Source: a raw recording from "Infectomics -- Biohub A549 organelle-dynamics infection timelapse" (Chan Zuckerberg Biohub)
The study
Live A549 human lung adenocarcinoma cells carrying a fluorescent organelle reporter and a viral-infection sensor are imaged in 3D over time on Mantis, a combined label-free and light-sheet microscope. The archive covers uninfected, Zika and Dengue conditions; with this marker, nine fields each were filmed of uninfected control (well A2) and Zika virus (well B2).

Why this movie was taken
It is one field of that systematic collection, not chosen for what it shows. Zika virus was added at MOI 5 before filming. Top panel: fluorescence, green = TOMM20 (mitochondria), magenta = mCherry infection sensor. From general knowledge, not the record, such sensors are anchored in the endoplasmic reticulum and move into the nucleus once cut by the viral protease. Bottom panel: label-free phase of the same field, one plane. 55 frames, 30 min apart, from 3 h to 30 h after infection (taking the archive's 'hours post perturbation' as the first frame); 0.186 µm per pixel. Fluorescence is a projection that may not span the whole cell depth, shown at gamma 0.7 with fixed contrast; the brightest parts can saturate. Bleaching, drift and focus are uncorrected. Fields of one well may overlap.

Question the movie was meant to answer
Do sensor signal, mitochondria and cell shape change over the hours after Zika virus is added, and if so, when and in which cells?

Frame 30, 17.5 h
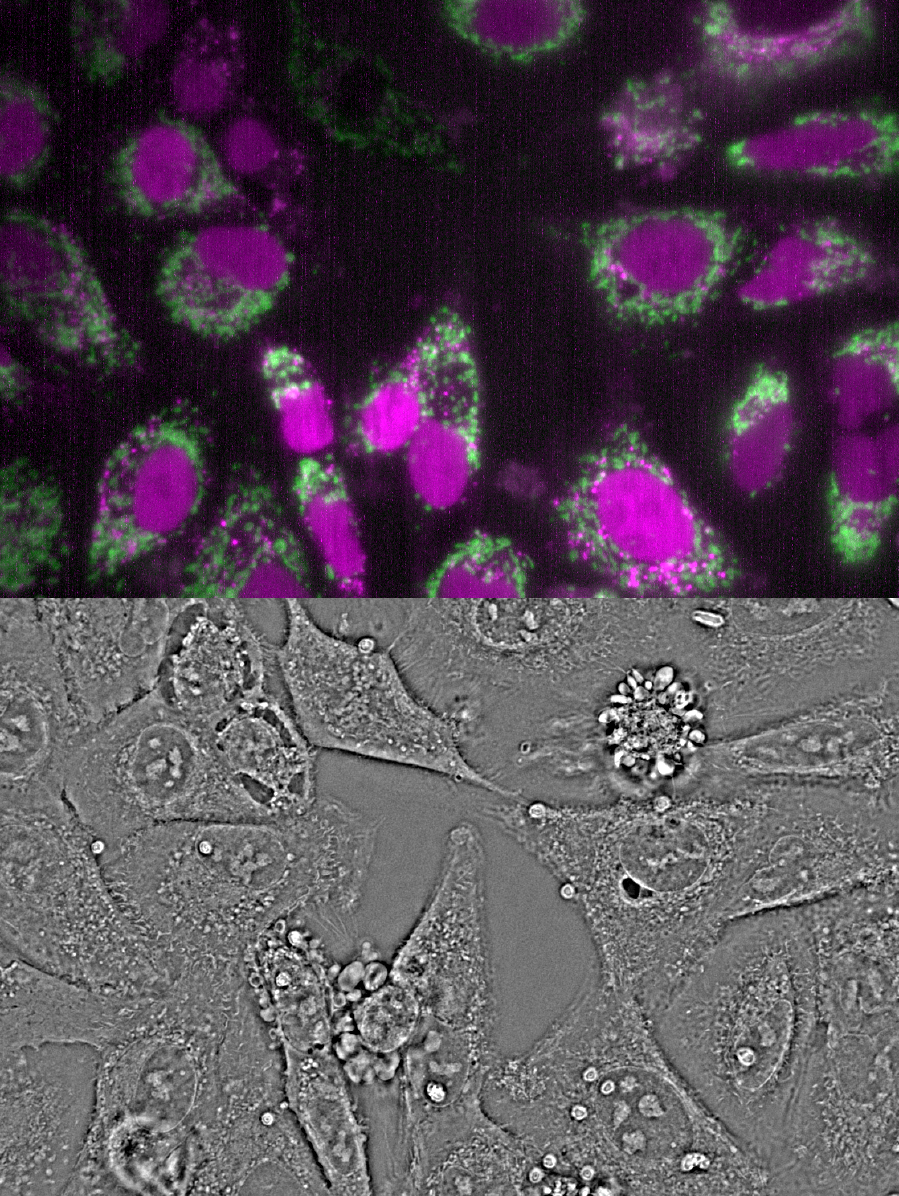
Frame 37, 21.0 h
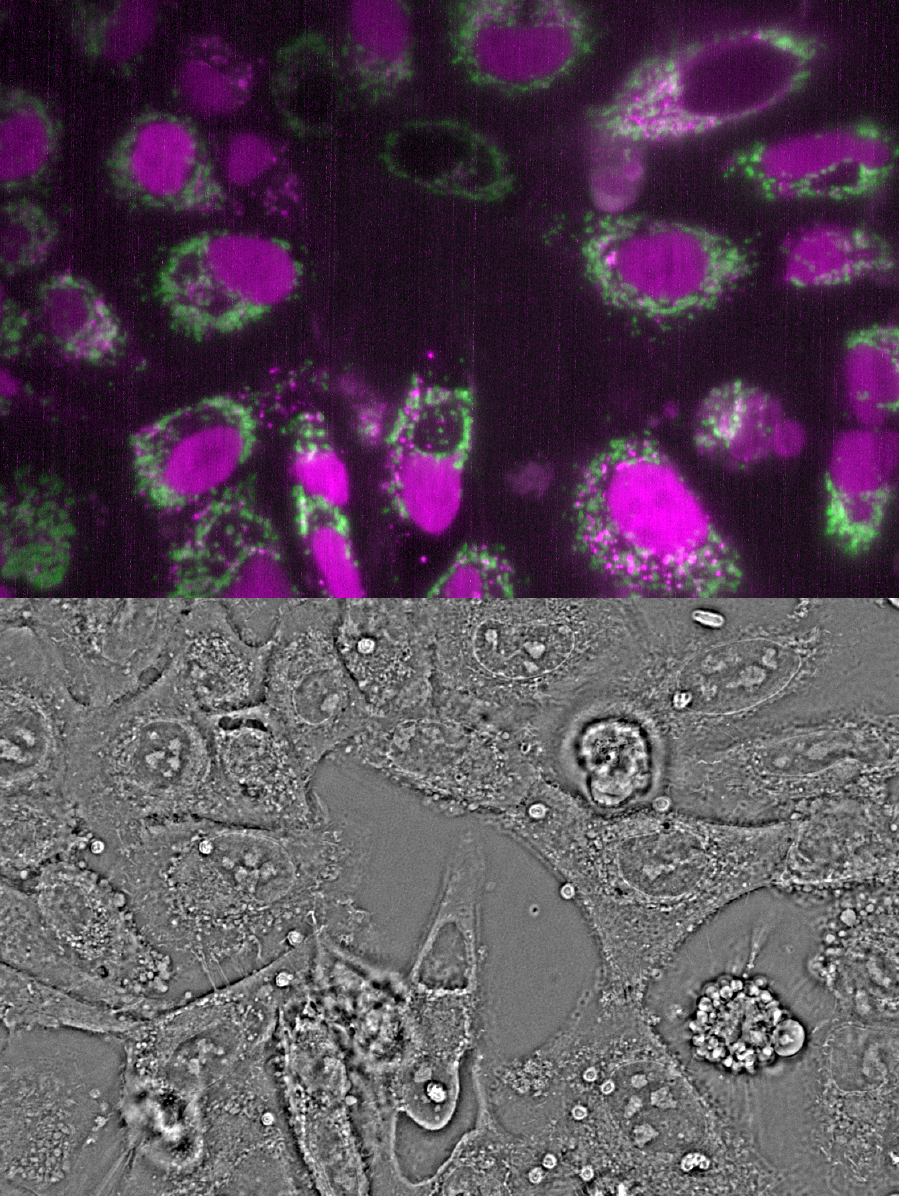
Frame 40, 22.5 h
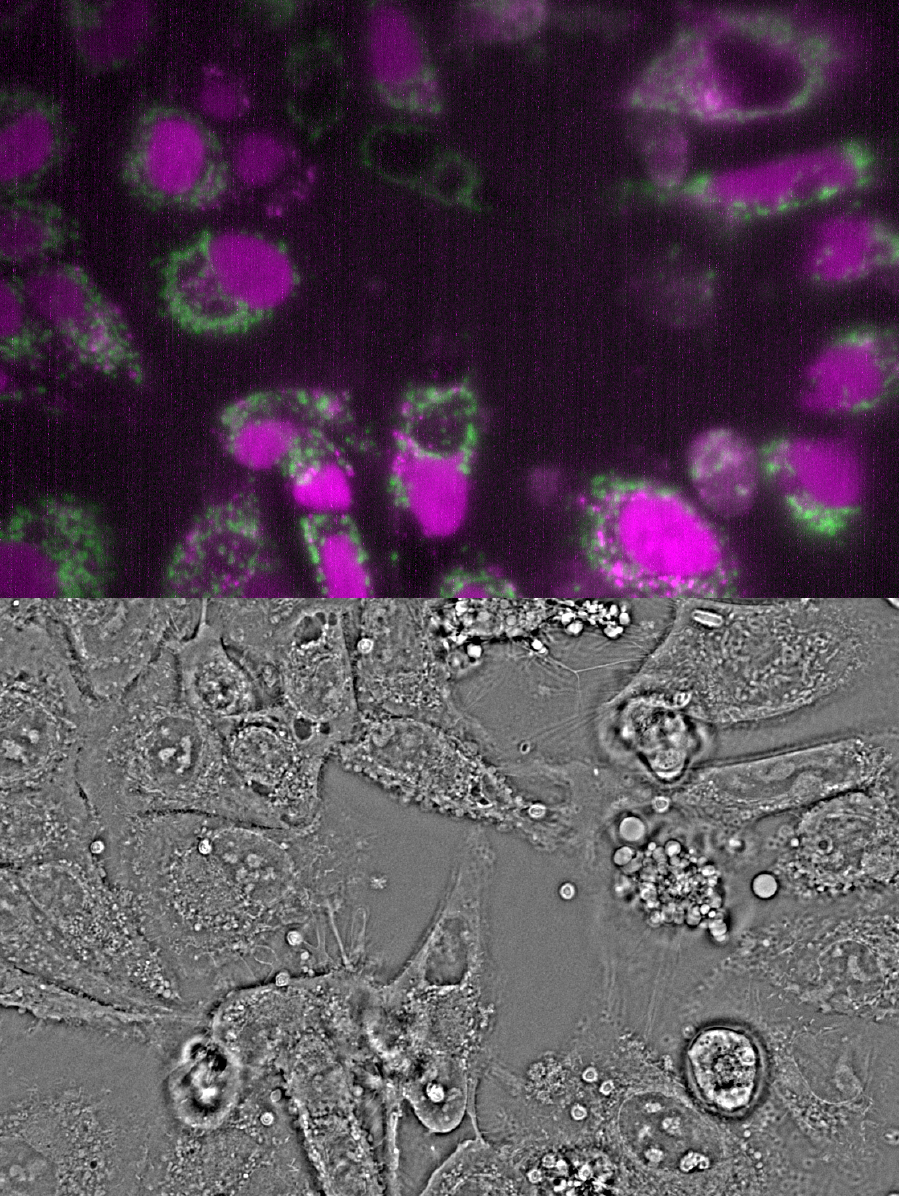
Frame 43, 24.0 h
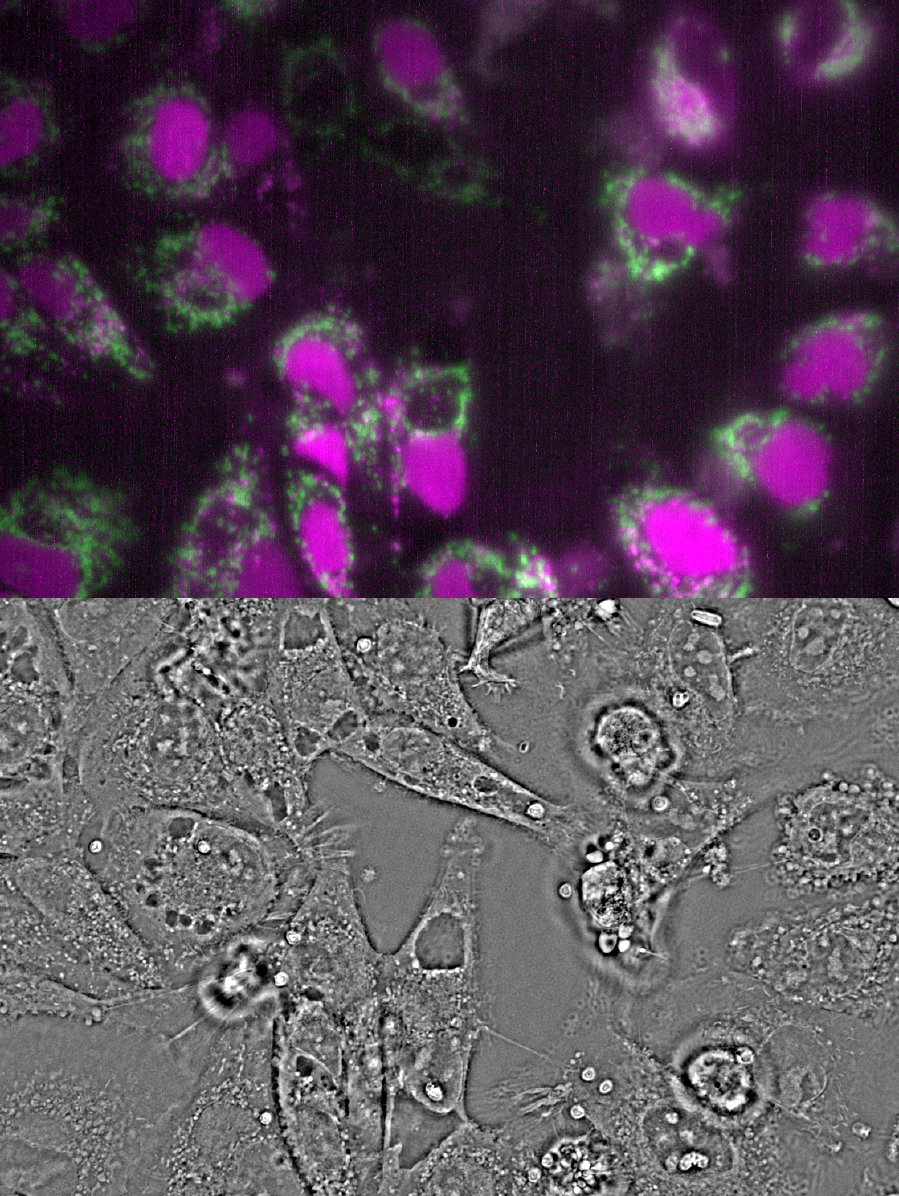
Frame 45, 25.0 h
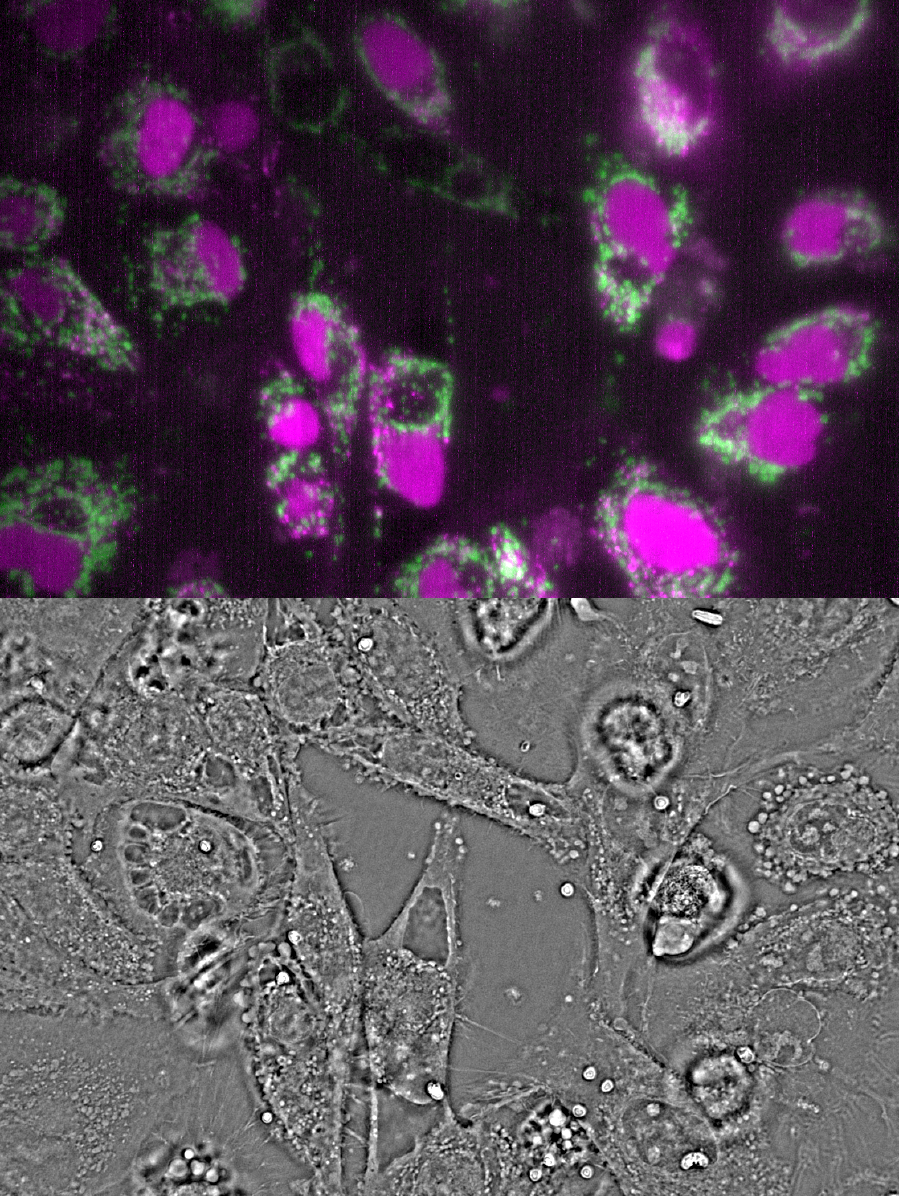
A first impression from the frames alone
A stable mitochondrial cage encloses a rounded organelle-poor zone for about 8 h before sudden death. Frames show mitochondria scattering at 17.5 h, then by 19 h forming a closed rim around a rounded, TOMM20-poor, granular zone. A few TOMM20 dots and sensor puncta lie inside it. The zone keeps its size and place until 26.5 h, and the nucleus ends in a flat face against it. The cell is a ball of blebs by 27.0 h. In other A549 work, Zika replication membranes and altered ER gather on one side of the nucleus (PMC13288479), so this could be a viral factory or aggresome-like mass seen as negative contrast. That identity is inference, because nothing in this movie marks it. A lasting cage ending in abrupt collapse would let such a compartment be timed live against protease signal and death.

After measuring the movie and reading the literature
Mitochondria ring a patch in one Zika-infected cell
In one measured Zika-infected lung cell, mitochondria clear from a roughly 10-micrometre patch beside the nucleus and ring it for about 7.5 hours, which may be the known viral replication compartment seen as a gap, although nothing in the movie labels it.

The observation is real, in one measured cell. In this Zika-infected A549 cell the cytoplasm ahead of the nucleus is packed with mitochondria at 12 h. It thins from about 15-16 h, and by 19 h is a TOMM20-poor zone rimmed by mitochondria. TOMM20 in a fixed disc, relative to the rim, falls from 1.02 at 12 h to 0.47 at 17.5 h and stays at 0.25-0.33 from 19.5 to 26 h; it fluctuates before closure. The traced zone is about 9-10 µm across in most frames and its rim is closed on at least 93% of directions in 16 of 16 frames. At 27.0 h the cell's place is empty and a blebbing mass lies beside it.

The zone is not an empty gap. Its fine phase texture is three to four times that of cell-free background, puncta of both colours sit inside, and it lacks nucleoli and nuclear sensor. By eye, the nucleus is flattened against it. The fluorescence projection may not span the cell depth, so exclusion is shown only for the depth imaged, though one-plane phase agrees.

Repeats are few. Unblinded, by eye and on single late frames, I find clear zones in 4 of about 40 sensor-positive cells and 0 of about 60 uninfected cells. Three are in this field, one is in field 000002, and field 001001 has none clear. One pair of adjoining holes in a control are nuclei with nucleoli.

The favoured explanation, about 65%, is the known flavivirus replication compartment seen in negative. Timing and place fit: HeLa compartments rise from 16 h, and Zika vesicles in A549 lie on one side of the nucleus by 24 h, later inside a vimentin cage. Frequency does not fit. About 80% of Zika-infected A549 cells are reported to have asymmetric vesicles by 24 h, so most would have to make no visible hole. Identity is untested: no viral, ER or vimentin label exists here, and the dim sensor proves nothing because cleavage removes it from the ER. A non-viral aggresome or simple mitochondrial retraction remains possible.

The nearest paper, PMC13288479, says mitochondria condense and colocalise with the mass in West Nile infection. Here they border the zone and are largely excluded; that, followed live in one cell, is what is left as new.

The suggested tie to sudden death fails: the lower-left zone persists to 30 h in a living cell, while a neighbour with no evident zone dies at 17.5 h. No paper accompanies the record.

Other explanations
1. Non-viral aggresome or centrosomal stress mass, with viral membranes elsewhere (about 17%). Same appearance; only NS3 or dsRNA staining separates it. It fits the low frequency better.
2. Late fragmentation and retraction of mitochondria from the Golgi/centrosome area without a solid body (about 12%). For: mitochondria turn punctate at the same time, rim TOMM20 also falls, frequency is low. Against: sharp lasting rim and flattened nuclear face (by eye).
3. Fluid vacuole (about 2%). Against: granular phase and interior puncta.
4. Second nucleus or overlapping unlabelled cell (about 1%). Against: no nuclear sensor, no nucleoli, gradual clearing of a mitochondria-filled region.
5. Projection, focus or depth effect (about 3%). The archive projection may not span the cell depth, so mitochondria above or below could be missed, and the zone may be thinner or less empty than it looks. Against it as a full explanation: 16 consecutive frames, interior puncta in focus, and matching texture in the one-plane phase. No averaging over time was applied, and no near-duplicate frames were found in 29-50. The cell was picked by the first reader as a striking case.

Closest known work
PMC13288479 (opened) is nearest. Same: A549, Zika, 24-30 h, replication vesicles massed on one side of the nucleus inside a vimentin cage; the text and Fig. 3J caption cover MitoTracker in West Nile-infected A549, with mitochondria colocalising with the mass. Differs: fixed cells, and a mitochondrial rim with exclusion is not described in the passages read. Left as new: a live time course of mitochondrial exclusion in one cell.
PMC10754076 (opened by keyword passages). Same: live imaging of perinuclear replication compartments 16-28 h after Zika, >80% of infected cells by 32 h. Differs: HeLa, ER marker; no mitochondrial result in the returned passages.
PMC13517270 (opened by keyword passages). Same: Zika compartment beside the nucleus around the centrosome; it cites a 2021 study (not opened) for the toroidal shape. Differs: fixed cells; no mitochondria in the returned passages.
PMC9640912 (opened by keyword passages). Same: live protease-cleaved sensor with an ER marker. Differs: dengue; suggests adding mitochondria but does not film them.
PMC8435300 (abstract only). Factories of deranged ER in Zika-infected glioblastoma cells by electron tomography.
PMC5340982 was requested but is not in the collection.

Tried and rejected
Cage as a general prelude to death: rejected, because a zone-bearing cell survives to the end and a neighbour with no evident zone dies. Vacuole and second nucleus: rejected on texture, nucleoli and gradual clearing.
My earlier statement that prevalence fits the literature is withdrawn: about 4 of 40 is well below 80%.
Automated nucleus segmentation merged with neighbours at frames 33-35 and failed from frame 45, so nuclear area and rim values that depended on it are not used there. An automated control count was not attempted, because uninfected nuclei are themselves holes. A check asked for a movie not in the list, and a check failed on an import.

